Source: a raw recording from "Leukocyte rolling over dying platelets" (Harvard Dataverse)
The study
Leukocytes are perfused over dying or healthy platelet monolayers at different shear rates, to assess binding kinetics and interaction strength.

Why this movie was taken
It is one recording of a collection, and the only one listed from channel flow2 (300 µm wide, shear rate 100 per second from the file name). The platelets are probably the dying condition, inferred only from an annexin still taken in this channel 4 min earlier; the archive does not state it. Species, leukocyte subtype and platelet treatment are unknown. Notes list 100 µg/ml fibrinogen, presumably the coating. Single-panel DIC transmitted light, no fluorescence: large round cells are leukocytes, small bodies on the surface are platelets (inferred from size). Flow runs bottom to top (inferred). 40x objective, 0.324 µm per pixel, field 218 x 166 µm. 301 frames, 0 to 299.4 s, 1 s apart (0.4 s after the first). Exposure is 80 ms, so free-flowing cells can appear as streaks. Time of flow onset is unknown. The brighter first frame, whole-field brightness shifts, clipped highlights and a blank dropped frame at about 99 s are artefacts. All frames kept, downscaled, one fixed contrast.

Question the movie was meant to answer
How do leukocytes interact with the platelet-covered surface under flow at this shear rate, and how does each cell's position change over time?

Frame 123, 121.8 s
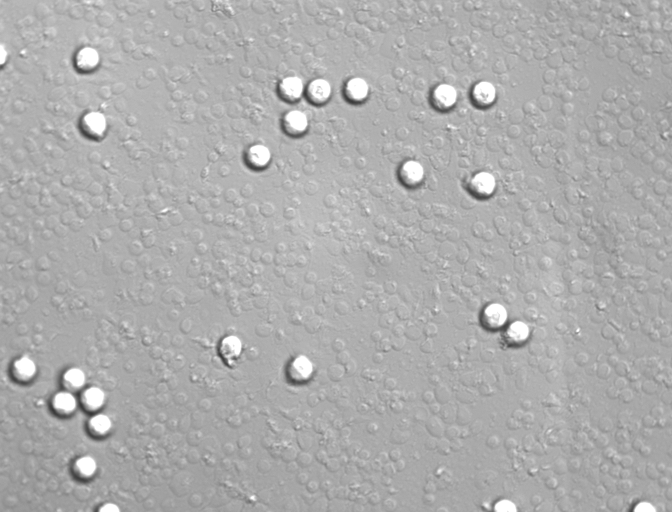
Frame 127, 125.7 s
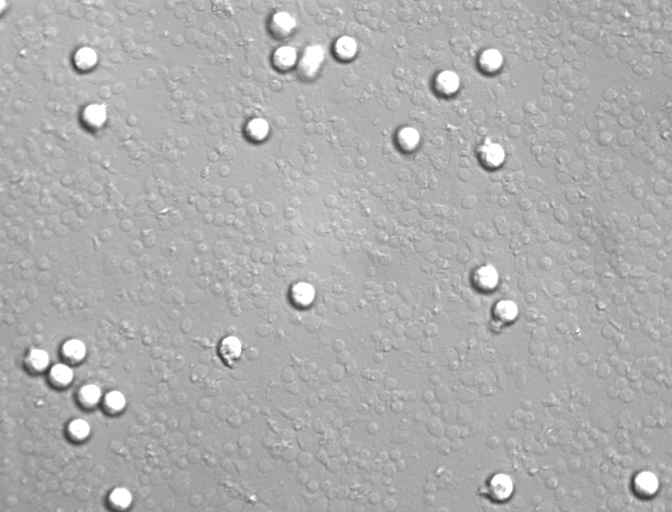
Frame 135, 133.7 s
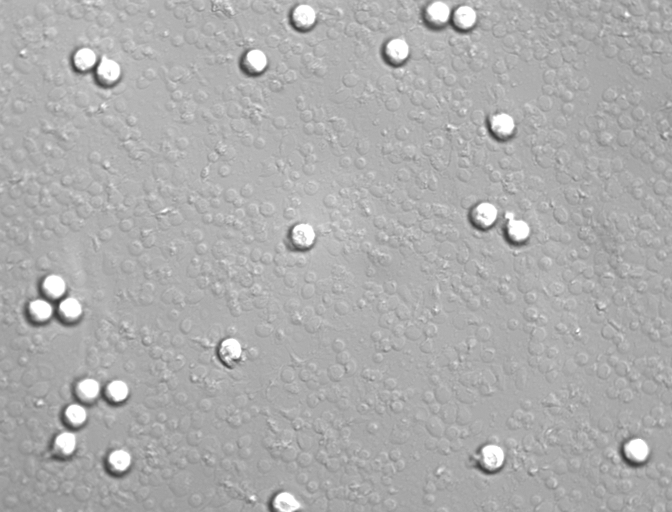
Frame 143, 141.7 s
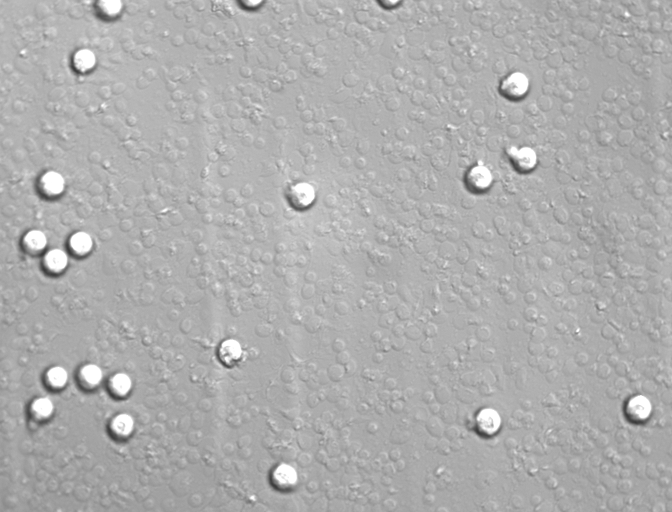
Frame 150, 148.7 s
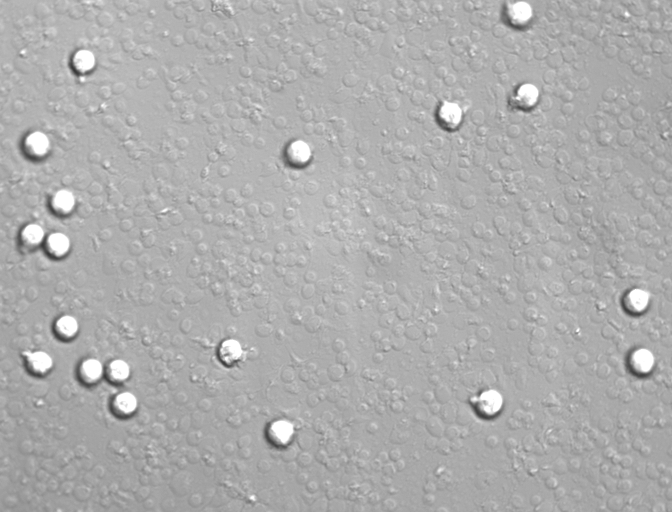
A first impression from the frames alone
An arrested leukocyte builds a forked upstream front and moves its whole body against the flow. Seen: this cell changes from a round body to a narrow, rounded downstream end with a thin process on its upstream side (clear by about 175 s). The process broadens, forks (about 264-273 s) and becomes a slanting granular lobe by 299 s. My notes put the body shift at about 8 µm upstream at a fairly steady pace, while nearby rollers pass downstream and the platelet discs stay fixed. Established: drag alone pushes cells downstream, and upstream crawling is known for some leukocytes on integrin ligands. Inference: the cell is polarising against the flow and crawling on the platelets, and the fork may be a front sampling two anchor points. Upstream migration on a possibly dying platelet floor at vein-like shear is not mentioned in the background.

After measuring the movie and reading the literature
Arrested leukocyte crawls upstream over platelets
One of four white blood cells that stopped for a minute or more on a platelet-covered surface pushed a thin front against the flow and its body followed by about eight micrometres in three minutes, which looks like a crawling behaviour already described near platelet clots.

What cannot be tested here comes first: there is no flow stop, actin or integrin block, or fixed-cell control, so active crawling is inferred from motion and shape. One test came out partly against it: a bright bead on the process stays fixed to the platelets for 40 frames while the body approaches it.

What is seen is solid for one cell. Of four cells that stay slow for at least 60 s, one travels upstream on the scale of its own diameter, one shifts about 3 um and stalls, and two do not move upstream. Around the reported cell the platelets stay within 0.2 pixel. Its downstream edge shifts 8.1 um against the flow between frames 128 and 301 at 3.1 um/min, R2 0.992, without the decay expected of recoil. Its upstream tip moves about 11.5 um over substrate that carried no visible process at arrest, slips back slightly, then reorients to the left. The tip could be measured in 62 frames only. Because the tip passes some 30 pixels beyond the stationary bead, a fixed tether cannot explain the whole event, though pulling on an anchor may contribute and may dominate the first seconds.

The first reader's timing needs correcting: the process is visible from about frame 140, not 175, and two prongs by frame 235. One continuous front edge spans the prongs, so thick ridges beside a thin lamella fit better than a front sampling two anchor points.

Passive tethers are real in this dataset. A cell at 1800 per second moves upstream while its tether end stays roughly in place, and cell C hangs on a bead-like process before it leaves downstream. The spread-platelet movies at 100 and 300 per second contain one arrested cell in total, so neither repetition nor absence can be judged. The dying state of the platelets is itself inferred.

The record mentions only rolling and binding, and no source paper was found. The behaviour is of a known kind. Granulocytes crawl among thrombi at 100 per second at 0.014-0.21 um/s, which brackets the 0.05 um/s here. Neutrophils near thrombi on collagen favour the counter-flow direction but move mainly with the flow on fibrinogen. Upstream crawling is also known on ICAM-1 and on endothelium. What is left is one upstream crawler on a thin platelet layer, presumably on fibrinogen, without evident thrombi. It shows that this can happen, not how often, why, or whether dying platelets matter. Flow-stop and flow-reversal recordings of many arrested cells would decide.

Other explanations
1. Shortening of a tether or process fixed upstream, as the main cause: about 0.11. For: the bead is stationary for 40 frames; drift begins before any process is seen (frames 126-139), so an unseen tether could act; C sits on a bead-like upstream process and later leaves downstream; the 1800 per second cell moves upstream while its tether end stays near y 330-345 (position read by eye and a coarse contrast profile). Against: in A the front itself goes 30 px beyond the bead, and the pace does not decay.

2. Spreading in place: about 0.04. For: area rises about 20%. Against: rear moves 8 um and centroid 9.5 um.

3. Drift, flow reversal or pushing by neighbours: about 0.02. Platelets move at most 0.2 px, rollers continue downstream, contacts are brief.

Sub-claim, fork as two anchor points being sampled: about 0.15. One front edge bridges the prongs.

Cue (shear sensing, platelet chemoattractant, chance direction): not separable with one cell.

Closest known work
Nearest: PMC11552338 (passages read): neutrophils in flow chambers crawl around platelet thrombi on collagen with a counter-flow preference at low shear, up to 200 per second; flow stop abolishes it; ascribed to chemoattractant from growing thrombi. Same: platelets, low shear, upstream leukocyte crawling. Differs: whole blood and growing thrombi on collagen; on fibrinogen their neutrophils moved predominantly with the flow. Left as new: one upstream crawler on a thin platelet layer, probably on fibrinogen, without evident thrombi.

PMC8819951 (passages read): granulocytes crawl among thrombi at 100 per second, instantaneous 0.014-0.21 um/s, mean 0.116; some slow and spread. Same shear and speed range; direction not given in the passages read.

PMC10443630 (passages read): leukocytes crawl on and between thrombi at 90 um/h; flow direction not given in the passages.

PMC10651737 (review, passages read): upstream migration of T cells and, with Mac-1 blocked, neutrophils on ICAM-1. Different substrate.

PMC10503216 (passages read): half of long-crawling neutrophils go against flow on endothelium, ICAM-2 dependent. Different substrate.

PMC3675111 (passages read): neutrophil adhesion to and transmigration across adherent platelets; no flow seen in the passages.

PMC8230032 (abstract only): neutrophil tethers, relevant to rival 1.

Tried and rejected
Threshold masks merged the cell with rolling neighbours; early mask passes gave none or 53 usable frames. I used the subpixel downstream edge for the rear and 62 neighbour-free frames for the tip.

Collision as trigger: the process appears just after a roller passes (frames 133-138), but rear drift had begun near frame 126, so not established.

The 1800 per second upstream mover as a replicate: rejected, it hangs on a tether.

The first crop of cell B was misplaced and redone.

Could processing have made it? Frames are single DIC exposures, no projection or averaging; downscaling is 2x and the contrast fixed. Clipped highlights hide detail inside the bright body and DIC shading shifts apparent edges by a few pixels, but neither gives a 25 px shift. The brightness threshold could move the rear edge as the cell flattens; the unclipped outline shows the same shift. This cell was picked because it looked unusual, so it says nothing about frequency.

